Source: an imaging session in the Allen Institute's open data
# Inhibitory neurons in the visual cortex of a mouse that sees the change but rarely reports it

For an hour this mouse watched stripes flash on a screen. Then the flashes stopped, and over a quarter of the inhibitory neurons recorded in its primary visual cortex became more active than in any comparable stretch of that hour. Many of them lay just under the cortical surface. The stimulus that drove most of their neighbours had apparently been holding them down.

The session has two more surprises. The inhibitory cells carried a precise record of which pattern was on the screen, but for vertical stripes part of that record turned backwards when the mouse rested for more than a few seconds. And although the mouse's licking suggested that it had barely learned its task, both its cortex and its legs registered the events it was supposed to report.

## The circuit and the experiment

Other work divides cortical inhibitory neurons into a few families. Parvalbumin (PV) cells respond quickly and inhibit the cell bodies of excitatory neurons. Somatostatin (SST) cells are recruited more slowly and inhibit dendrites, as well as other inhibitory cells. Cells that make vasoactive intestinal peptide (VIP) mainly inhibit SST cells and are inhibited by them in return. Layer 1, the outermost layer, has its own inhibitory cells, many marked by the gene Ndnf.

In this six-month-old female mouse, the calcium indicator jGCaMP8s was targeted to all of these families at once. That lets their activity be compared moment by moment, but it does not reveal which cell belongs to which family. Every assignment below is a guess from how the cells behave. The recording followed 789 cells, about eleven times a second, in eight planes from 41 to 262 µm deep, spanning layer 1 and layer 2/3. Activity is given as the percentage by which a cell's fluorescence exceeds its baseline, and differences as percentage points. Response delays are pooled over many flashes and may run 20 to 30 ms short.

The mouse was head-fixed on a running disc, at an early stage of training. A striped pattern, or grating, appeared for 250 ms every 750 ms, with a grey screen in between. Among 4,796 flashes, the grating switched between vertical and horizontal 243 times. Licking just after a switch earned water, and licking too early postponed the switch. Twenty-four switches came with free water, at the start or after ten misses in a row, and the mouse earned a reward on only 21 of the other 219. It ran for 69% of the hour. "At rest" below means slower than 5 cm/s, which includes fidgeting and drinking.

## Inhibition comes in three time courses

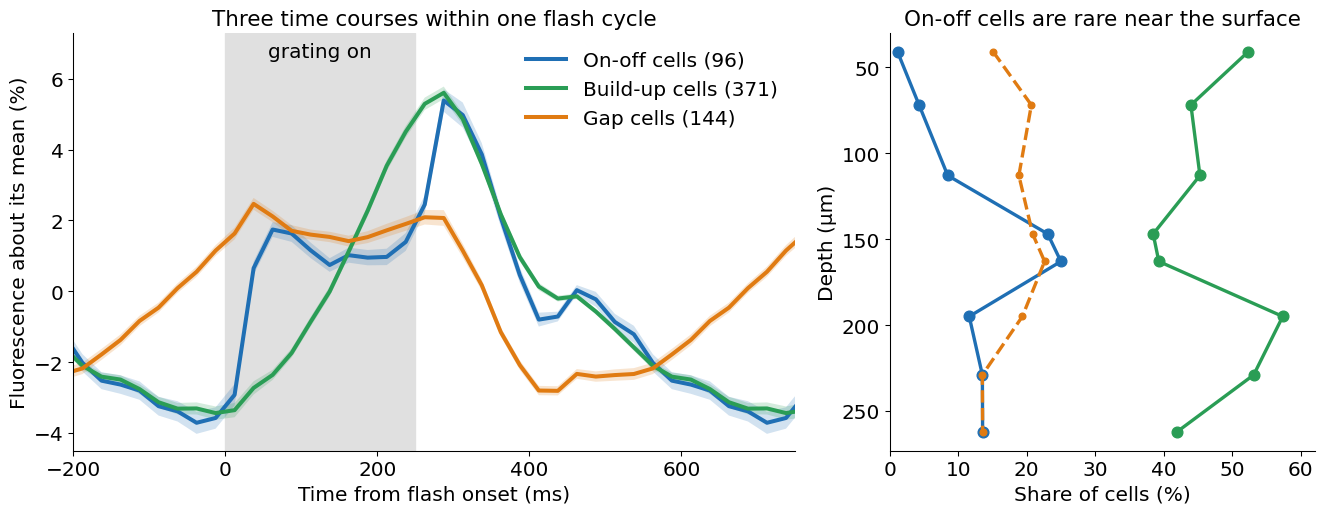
Nearly every cell, 94%, followed the rhythm of the flashes reproducibly. They did not follow it together. Three time courses stood out, although they grade into one another and 178 cells fitted none of them.

On-off cells (96 cells, 12%) jumped by about 5 points within roughly 50 ms of the grating's appearance, held level, and jumped by another 3 points when it vanished. They made up 24% of the cells at 147 to 163 µm and 13% of those deeper down, but only 3% in the two most superficial planes. The superficial cells were no noisier, so the scarcity is not simply a failure to detect them.

Build-up cells (371 cells, 47%) climbed steadily through the flash, gaining about 9 points and peaking just after it ended. They were common at every depth. Gap cells (144 cells, 18%) began to rise during the last 200 ms of grey, before the next grating had appeared, and stopped rising soon after it came on.

The end of the flash left an echo. Activity fell steeply across the population, and then more than a hundred cells rebounded about 200 ms after the grating had gone, with nothing new on the screen. All three time courses were present at rest. At least three quarters of each group kept its signature when the glow of the surrounding fibres was subtracted in full.

The speed and depth of the on-off cells suggest PV cells, which receive strong, fast excitation and are essentially absent from layer 1. The build-up resembles SST cells, whose excitatory synapses strengthen during sustained input. That group is too large and too superficial to be SST cells alone, however, and a calcium signal also builds up during perfectly steady firing. Whatever the identities, the same 250 ms stimulus recruits different inhibitory cells at its beginning, through its middle and in its absence.

## A blank screen releases the superficial cells

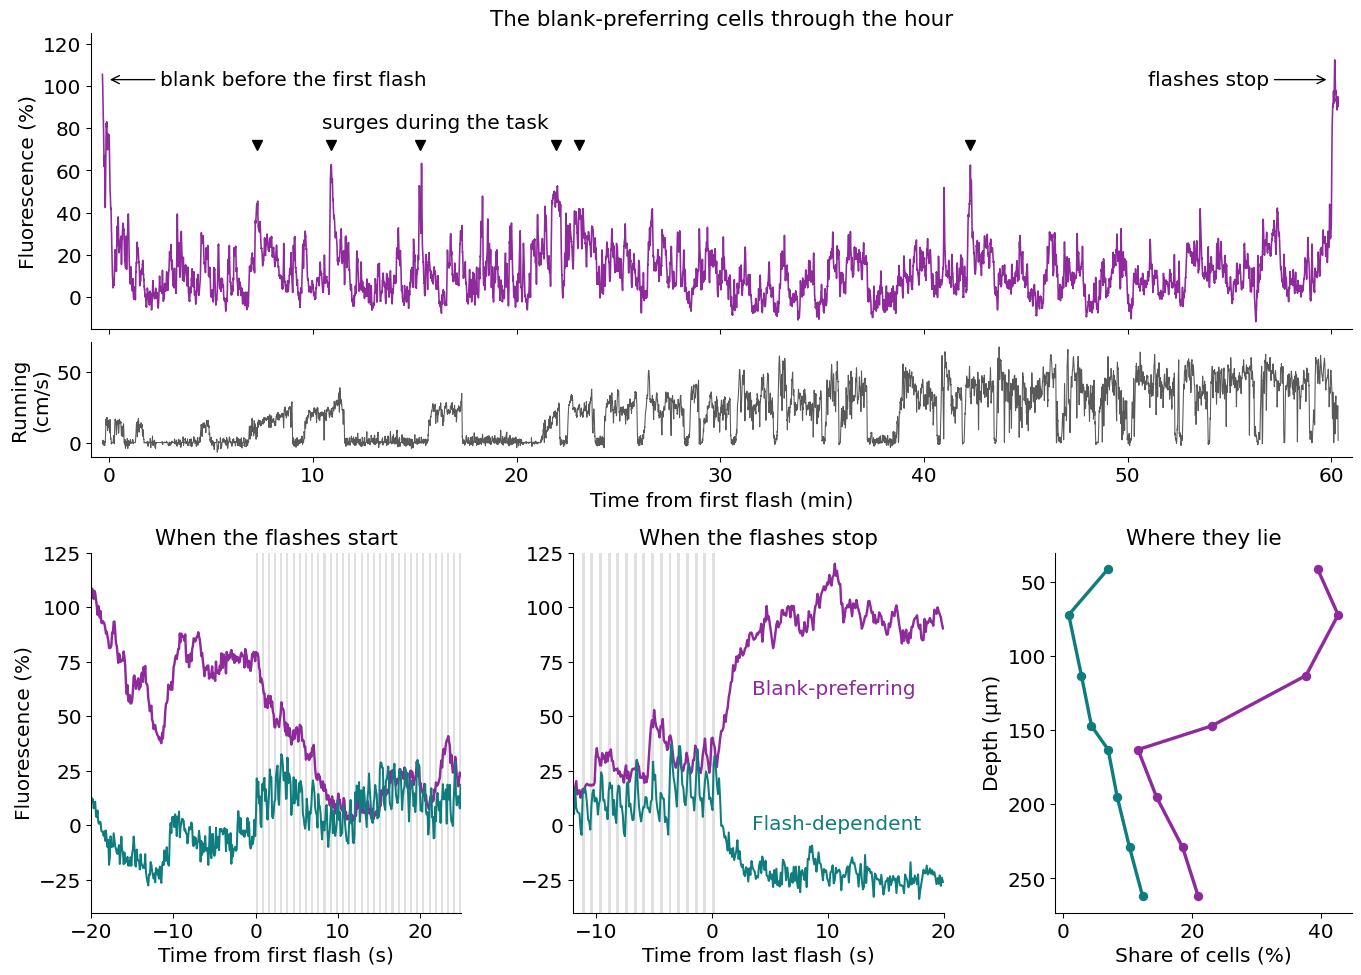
After the last flash the screen stayed blank, presumably the same grey, for 20 seconds. Over the final 17 of these, 213 cells (27%) were more active than in any equally long stretch of the task. Their median activity went from 11% in the preceding two minutes to 85%. The rise was half complete about 1.7 seconds after the last flash and was still holding when the recording ended. The mean of the whole inhibitory population tripled, from 12% to 39%.

These blank-preferring cells made up 43% of the two uppermost planes and 17% of the three deepest. A smaller set of 53 cells did the opposite, sinking from 11% above their baseline to 23% below it. These flash-dependent cells lay mostly deeper, and all but two were build-up or on-off cells.

Running cannot easily explain the rise. Running raised activity in most cells, yet the mouse slowed from 39 to 19 cm/s when the flashes ended. Nor did the whole image simply brighten: the raw light from the blank-preferring cells rose by 31% and that from the tissue around them by 6%.

The ending happened only once, but the blank screen before the first flash gives an independent check. There, 99% of the same cells were more active than they were early in the task, with a median of 64% against 14%, measured from the baseline they settled to a few minutes later. They fell as soon as the flashes began. Of the flash-dependent cells, 96% were less active on that first blank. The opening effect was about two-thirds the size of the closing one, so most of the release needs neither an hour of adaptation nor the surprise of a missing flash.

Little of this shows in the response to a single flash. Only 54 cells (7%) were measurably less active during a flash than just before it, or about a fifth with the surrounding glow subtracted in full. Sixty-seven of the blank-preferring cells were in fact build-up cells, rising with each flash while the train as a whole kept them low. The suppression evidently outlasts the half-second gap.

The ending also puts the gap cells in a different light. Their rise before each flash looks like anticipation. But when the next flash failed to come they kept climbing, and settled at a mean of 69%, compared with 17% beforehand. Their ordinary ramp may be only the start of a recovery that each new grating cuts short. It also depends on the animal's state, being only 40% as large at rest as during running.

Other work offers a mechanism. VIP cells ramp up between familiar images in this task, and ramp further when an image is omitted (Garrett and colleagues, 2020). They are suppressed by high-contrast gratings that drive SST cells (Millman and colleagues, 2020). In auditory cortex, SST cells also tightly control the sensory responses of Ndnf cells in layer 1 (Abs and colleagues, 2018). A plausible reading is that the flashes keep SST-like cells active, and that these restrain both VIP and layer 1 cells. If so, the session shows that ramping is already present during early training on gratings, before the task is mastered. No connection between the groups was measured here.

## The same cells sometimes escape while the flashes continue

Six times during the task, marked by triangles in the figure above, the blank-preferring cells surged together above 40% for between 3 and 27 seconds. Smaller surges were common. The flash-dependent cells dipped during all six, and the pattern across cells outside the surging group resembled the one on the blank screen, with correlations of 0.54 to 0.73. Mean running speed changed by no more than about 5 cm/s, although four surges came within about half a minute of the mouse setting off. None began within 13 seconds of a reward. The mouse had not stopped seeing: the population still identified the grating's orientation on more than 95% of the flashes that fell within surges.

Among the most extreme cells were three in the top plane, 41 µm down. They sat near baseline for almost the whole task, exceeding 50% for only about 1 to 2% of it, in a handful of bursts. On the final blank screen they peaked at 170 to 240%. A recording confined to the flashes would have classed them as nearly silent.

Something other than the screen can therefore switch this group on. VIP and layer 1 cells are known to be excited by acetylcholine, so bursts of arousal are a reasonable guess. A shift of gaze is another. No pupil or eye measurements were available to decide.

## The cortex signals the change, and the mouse brakes

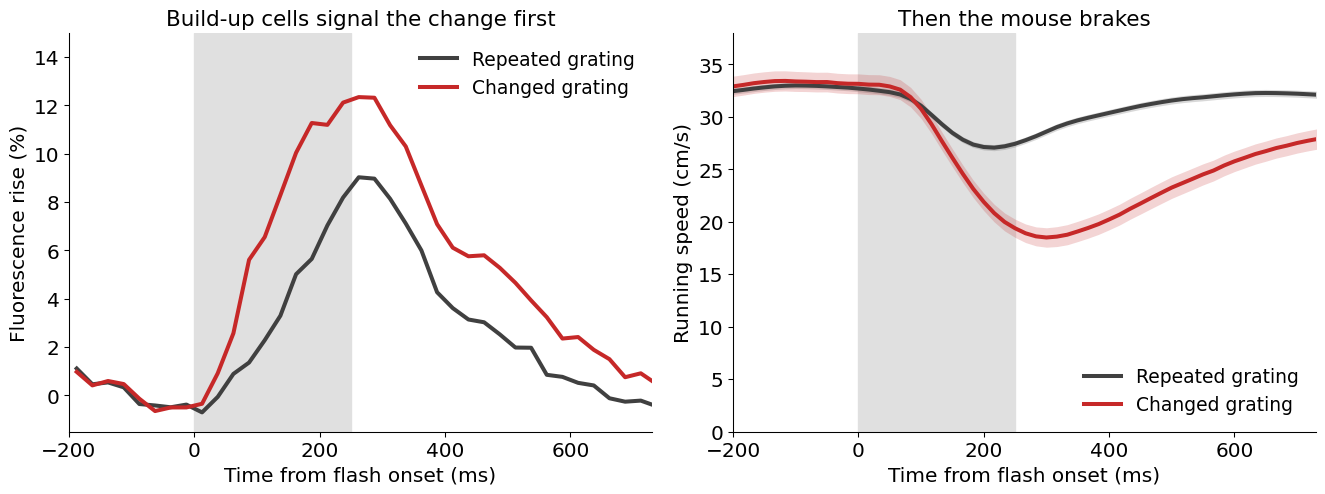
Judged by its licks, the mouse was close to chance. It licked 2,374 times in the hour, but after only 10% of the changes that brought no free water, and after 11% of comparable repeats. At rest it showed some skill, licking after 21 of 42 changes compared with 29% of repeats. During steady running it licked after just one of 162 changes.

Its legs told a different story. Even a repeated flash checked its stride, leaving it 12% slower on average about 300 ms after onset. A changed grating slowed it by 41%, from 33 to 20 cm/s, after which it ran on. Changes to horizontal stripes cut its speed by 54% and changes to vertical stripes by 26%. Horizontal stripes were the stronger brake even when repeated, at 18% against 7%. The braking was already strong in the first third of the session and did not grow.

The inhibitory cells registered the change earlier. On unrewarded changes, the mean response was 7.3 points, compared with 4.5 for the preceding repeats. In all, 197 cells responded more strongly and only 8 less strongly. Build-up cells gained the most, going from 6.5 to 10.8 points. The responses to changes and repeats separated within about 50 ms of flash onset, whereas running speeds separated at about 120 to 130 ms. By the next flash the enhancement was gone, and the response was briefly smaller than usual.

During running, the population's activity ranked a change above a repeat 99% of the time, in trials that had not been used to learn the distinction. It did about as well, 98%, on the 25 changes at which the mouse hardly slowed. Hard braking at a repeated grating brought no enlarged response. The signal is therefore not a by-product of braking. Nor does it dictate the braking: the size of the build-up cells' response was barely related to how much the mouse slowed, with a correlation of 0.1 to 0.2.

A signal this early and this brief is most simply explained by adaptation. Inputs tuned to the repeated orientation weaken, and the new orientation arrives through rested ones. The braking resembles the innate pause that mice make at a flash of light, which depends on the superior colliculus (Visser and colleagues, 2024), although it could also be a half-learned preparation to drink. In either case, most of this mouse's misses do not look like failures of vision. The change reached its cortex and its movements, but seldom triggered a lick.

## The code for vertical stripes partly reverses at rest

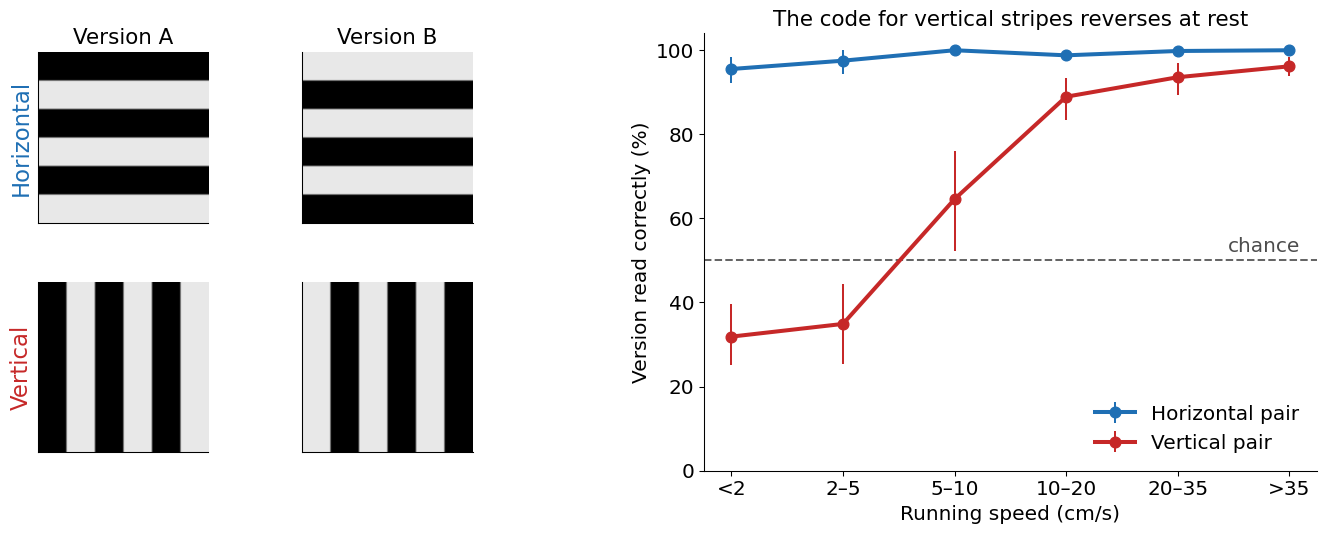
Inhibitory cells are often described as broadly tuned, but together these cells identified the orientation of a single flash more than 99% of the time during running and 97% of the time at rest. Individually, 254 cells (32%) preferred one orientation, about 170 of them horizontal once running is allowed for. Such preferences were found in 15% of the cells in the top two planes and 47% in the deepest three.

Each orientation also came in two versions, one rotated by 180° from the other. This presumably displaces the light and dark bars, as the sketch illustrates. The distinction was irrelevant to the task, yet 214 cells (27%) told the versions of at least one pair apart, compared with at most five when the labels were shuffled. Nearly all did so for the horizontal pair, and only 20 to 30 for the vertical pair. One cell at 147 µm averaged 85% for one horizontal grating, 28% for its twin and about 20% for either vertical grating. These cells evidently do not average their inputs so thoroughly as to lose the position of the bars.

During running, the population's pattern identified the version on 99.7% of horizontal flashes and 94% of vertical ones. When the mouse rested, the same patterns still worked for horizontal stripes, at 96%. For vertical stripes they gave the right answer only 32% of the time, reliably worse than guessing. At rest, each vertical grating tended to evoke a pattern closer to the one its twin had evoked during running. The reversal took time: accuracy was 52% in the first three seconds of a stop and 21% after ten seconds.

A general loss of responsiveness would push both pairs towards 50%, and could not push one below it. Slow drift is not the explanation either. Within the first 23 minutes, which held three quarters of the resting, accuracy was 95% while the mouse ran and 26% while it rested.

The likeliest cause is in the eyes. Head-fixed mice move their eyes mainly sideways, typically by 10 to 20° (Meyer and colleagues, 2020). A sideways shift leaves horizontal stripes unchanged on the retina but slides vertical stripes across it. In the published version of this task each bar is 12.5° wide, so a shift of about that size would exchange light for dark. The guess is that this mouse held its eyes in one position when running and in other, more variable positions at rest. Consistent with that, even patterns learned at rest identified the vertical version on only 59% of resting flashes, compared with 93% for the horizontal version. Without eye tracking, and with vertical and horizontal assigned by the usual convention for these gratings, this remains an inference. It does suggest that some apparent effects of running on a visual neuron are changes in what the neuron is looking at.

## Stopping for water quiets most cells, with striking exceptions

As expected from other work, running went with higher activity in most cells: 66% were more active and 7% less active. The 22 free rewards that arrived during running halted the mouse, and within a few seconds mean inhibitory activity fell from 14% to 6%. In all, 467 cells fell and only 16 rose. Rewards at rest lowered activity by only about 2 points, so much of the fall probably reflects the loss of the drive that accompanies running. Against that, nine brief spontaneous stops produced no reliable fall. Drinking, or the calm that goes with it, may contribute too.

One of the clearest exceptions was a cell in the deepest plane, at 262 µm. It averaged 47% at rest and 10% during running, while the tissue around it dimmed slightly at rest. It dipped during each flash, had the largest rebound of any cell afterwards, about 12 points, and rose to 76% on the final blank screen. Both running and gratings seem to suppress it. It may be a cell dominated by inhibition from the majority, firing whenever they fall quiet.

## What the session adds up to

This is one hour in one mouse, so it cannot say what learning changes. It does show that inhibition in upper visual cortex is far from a single quantity that rises with stimulation. Fast on-off responses and sharper pattern preferences lay mostly below layer 1. Nearer the surface, more than four cells in ten reached their highest sustained activity only when the screen was blank. For those cells, the half-second of grey between flashes was far too short to count as a resting state.

